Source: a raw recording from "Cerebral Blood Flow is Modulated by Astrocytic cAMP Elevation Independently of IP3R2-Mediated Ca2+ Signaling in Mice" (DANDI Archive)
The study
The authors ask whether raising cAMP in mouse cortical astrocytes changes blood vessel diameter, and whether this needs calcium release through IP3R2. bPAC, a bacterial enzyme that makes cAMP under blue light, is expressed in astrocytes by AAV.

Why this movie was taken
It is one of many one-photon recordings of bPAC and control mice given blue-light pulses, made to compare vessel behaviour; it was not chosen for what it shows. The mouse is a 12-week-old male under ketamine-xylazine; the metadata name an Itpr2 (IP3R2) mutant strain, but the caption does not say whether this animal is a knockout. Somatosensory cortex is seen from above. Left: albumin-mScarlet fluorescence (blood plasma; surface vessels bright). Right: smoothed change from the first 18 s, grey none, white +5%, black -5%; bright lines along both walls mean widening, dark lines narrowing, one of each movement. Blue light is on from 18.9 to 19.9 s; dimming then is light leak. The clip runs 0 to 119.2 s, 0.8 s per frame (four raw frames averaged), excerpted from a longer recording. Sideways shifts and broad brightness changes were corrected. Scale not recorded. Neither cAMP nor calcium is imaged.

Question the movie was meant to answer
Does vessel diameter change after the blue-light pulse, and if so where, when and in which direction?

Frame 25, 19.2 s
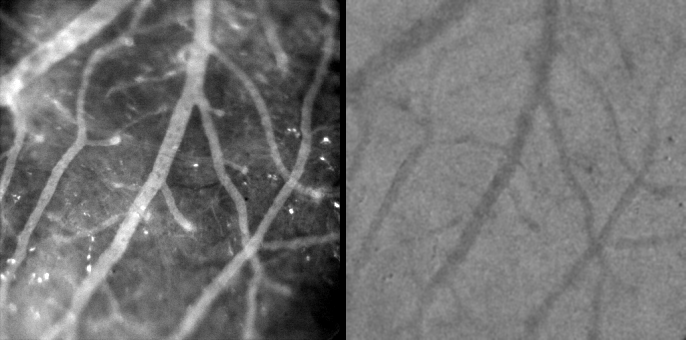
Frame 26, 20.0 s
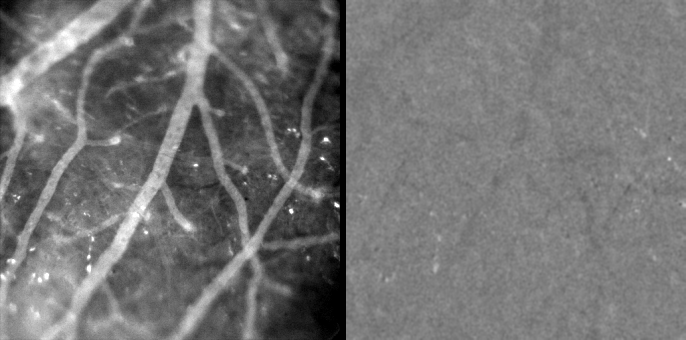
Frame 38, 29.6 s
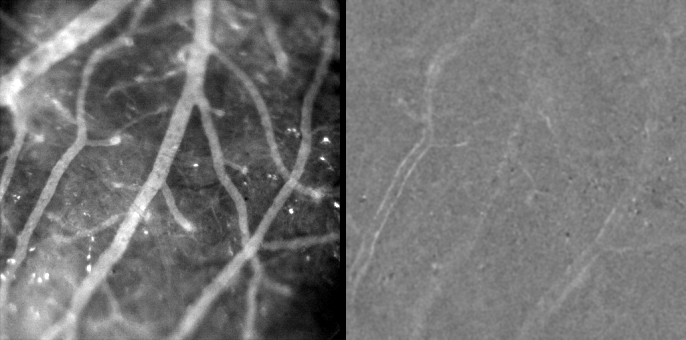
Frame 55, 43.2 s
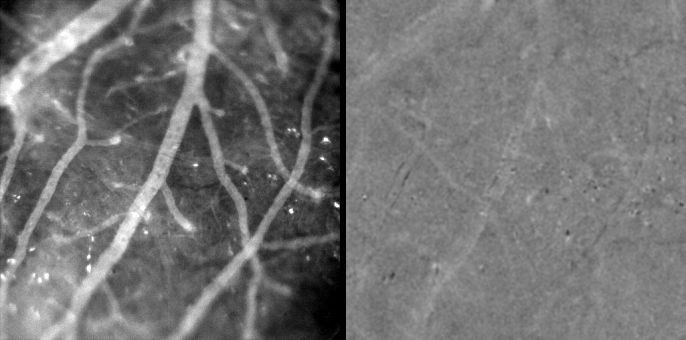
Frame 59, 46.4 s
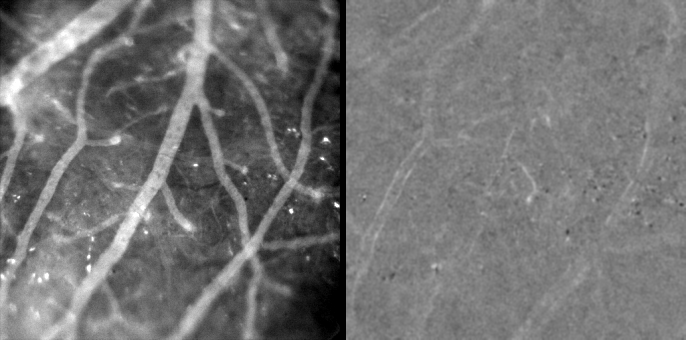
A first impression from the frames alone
Both probable arteries dilate about 5 s after blue light, hold for over 10 s, then lose the dilation abruptly and together. Seen: paired bright wall lines appear by 24.0 s, run along the whole left lower limb and side branch from about 27-28 s, and are gone by 43.2 s, when a short stretch shows paired dark lines. My notes give about 6% on the left limb and 2-4% on the right, against 2-3% drift before light and about 1% in the trunk. Established: cAMP-linked signals can relax smooth muscle, and blue light alone can dilate arterioles in naive mice. Inference: the onset and duration suggest a light response, but the fast, shared end is unlike the slow decay expected of cAMP alone. Either muscle actively re-contracted or a vasomotion swing cut into the dilation. One trial and an unknown Itpr2 genotype leave the cause open.

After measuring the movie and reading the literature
Arteries widen after light, then briefly narrow together
After a one-second blue-light pulse, two surface arteries of one mouse brain widened for about 15 seconds, dropped to resting width together at 43 seconds, and widened again about three seconds later, so the sudden end looks like a slow shared rhythm cutting into the response, although a link to the pulse is not excluded.

The deciding tests, repeated pulses, sham trials and blood pressure, do not exist here, so cause is inference throughout.

Two surface vessels behave as arteries: their width swings together with a period near 8-11 s (r 0.88 before light), while the trunk and its branches change little. Published vasomotion likewise appears in arterioles and not venules (PMC10942987).

After the pulse, 5 of 5 artery segments widened: left +5.0 to +6.2% over 28-42 s, side branch +6.9%, right +2.6 to +3.8%, trunk +0.9%. The upper right artery never stayed above its threshold. The reader's onset near 24 s is a brief bulge of one stretch (8.6-8.7% against 1.3-2.6% in its flanks); the left artery widened as a whole from about 26-28 s. Whether the bulge seeded the response is not shown, and a control artery has recurring bulges.

Between 41.6 and 43.2 s all five segments fell, to about or below resting width except the side branch (+1.3%), without movement or focus change. The dilation was interrupted, not lost: it returned by 47.2 s and recurred until about 72 s.

Sustained dilation appears in 2 of 4 bPAC movies, both from this mouse, and 0 of 2 controls. In the second field it began near 22-24 s, reached about +8%, faded over a minute and was notched too: one artery went from +10.6% to -0.8% and back within 6 s while its branch stayed wide; a sharp narrowing also preceded the light. Other-subject bPAC movies show about 2% and nothing convincing. One control segment rises 2-2.6% at the same time but swings repeatedly, and control tracking is patchy.

Best reading: a slow response to the light, probably needing bPAC, with shared vasomotion on it; the collapse is one deep trough. Against this, the trough is 2-6 times any pre-light fall, in a baseline of only two cycles, and 3 of 4 bPAC movies but no control have troughs at 43-46 s. That was noticed afterwards, and the two same-mouse waveforms do not match, so pulse-locking stays open.

Averaging four raw frames limits timing to 0.8 s, hides faster order between arteries, and cannot create opposite wall movements lasting seconds. Brightness correction could tint whole vessels, as perhaps in the trunk, but not draw paired wall lines. The excerpt omits earlier baseline that would show how often such troughs occur.

Light alone can dilate naive arterioles (PMC5290324); two controls weaken but do not remove that rival. Genotype is not given, so IP3R2 cannot be judged. The source paper was not available; its title makes the vessel response its main topic. What may be new is only this notched shape, in one mouse.

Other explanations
1. Pulse-locked or pulse-reset re-contraction about 24 s after light. For: troughs at 43.2 s here, 45.6 s in rec_16130156, 44-45.6 s in rec_16130193, all recovering by 46.4-47.2 s; control rec_16130179 is at +0.8 to +1.1% then, and control rec_16130178 only drifts gently down. Against: noticed afterwards; detrended traces of the two same-mouse movies do not match at 22-60 s (r 0.04-0.07, shift test p 0.36-0.45); rec_16130193 matches at 60-118 s (r 0.46-0.54, p at most 0.01) better than at 22-60 s (r 0.35-0.48, p 0.06-0.16), among 18 uncorrected comparisons; rec_16130156 also dips at 39.2 s; the dilation returns. 0.18.
2. Systemic swing (blood pressure, breathing, arousal) as the source of the shared trough. For: zero lag in separate arteries. Against: nothing decisive; no physiology. It is a source of vasomotion rather than an alternative to it. 0.4 as that source.
3. Blue light alone dilates arterioles (PMC5290324, naive mice). For: direction; ketamine-xylazine was used there too. Against: 0 of 2 control movies dilate in a sustained way, one of them with a 3 s pulse; but few, different fields, power unknown. 0.25 for the plateau.
4. Chance vasomotion for the whole dilation. For: swings are large, z only 2.5-5 here and 2.2-4.4 in the five main artery segments of rec_16130156, one pulse per field, 2 of 4 bPAC movies. Against: the 28-42 s mean (+6.3%) beats any later 18-frame mean (+3.6%), and it recurs in the same mouse. 0.15.
5. Movement, focus, display or processing artefact. Both walls move outward in the raw-difference panel and in my own subtraction; registration and sharpness are steady. Below 0.03.
6. The 24 s bulge seeds a conducted dilation. No travelling front resolved: the rest rises almost together at 26.4-28 s; the right artery has a blip at 24 s too; a control artery has recurring focal dilations of 5-8% and weaker ones before light. 0.12.

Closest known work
NEAREST FOR THE COLLAPSE: PMC10942987 (opened, passages): vasomotion near 0.1 Hz in arterioles, not venules, of pentobarbital-anaesthetised mice, amplitude about 3-5% of radius. Same: period, vessel type. Differs: no light-evoked dilation; synchrony examined only along about 70 micrometres.

NEAREST FOR THE DILATION: PMC5290324 (opened, passages): blue light alone dilates arterioles in naive mice with a smooth-muscle calcium decrease. Same: light, direction. Differs: no bPAC, fibre over a window.

PMC10487464 (opened, passages): same albumin-mScarlet thinned-skull imaging and blue LED; astrocytic Gq instead of cAMP, awake; both groups dilated for about 10 s.

PMC4468581 (opened, passages): astrocytic ChR2 raises flow with onset about 0.7 s and gradual return; light had no effect in normal mice. Differs: channel, flow not diameter, faster.

Not opened, abstract opening only: PMC11023696 (globally synchronised vasomotion, visually driven, awake); PMC7935492 (conducted arteriole dilation from capillary TRPA1).

Left as new: only the particular combination, a slow dilation after bPAC light in one mouse notched by a trough shared by two arteries; and that with the source paper unread.

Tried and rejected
- Movement, focus change, duplicated frames as cause of the collapse: rejected.
- Waveform locking of this movie and rec_16130156: not found.
- Focal 24 s stretch as a spreading source: no front resolved at 0.8 s per frame; focal events also in a control.
- Focal stretch as the site of the 43.2 s narrowing: stretch -2.5%, flanks -2.3%, upstream -2.4%, so the whole artery narrows.
- Blank control kymographs came from missing values in smoothing; redone.
- Traces with many failed sections (rec_16130198 'd' 74%, rec_16130193 'bottom' 79%) were not used; rec_16130178 'main' (80%), rec_16130179 'leftthin' (80%) and 'rb' (48%) are weak evidence.
- The rec_16130193 upper-left vessel (+14% at 67 s) shows one bright and one dark wall in places, so it was not counted as dilation.
- Not tested: saturation of the left panel, and the earlier part of the recording, which the clip leaves out.

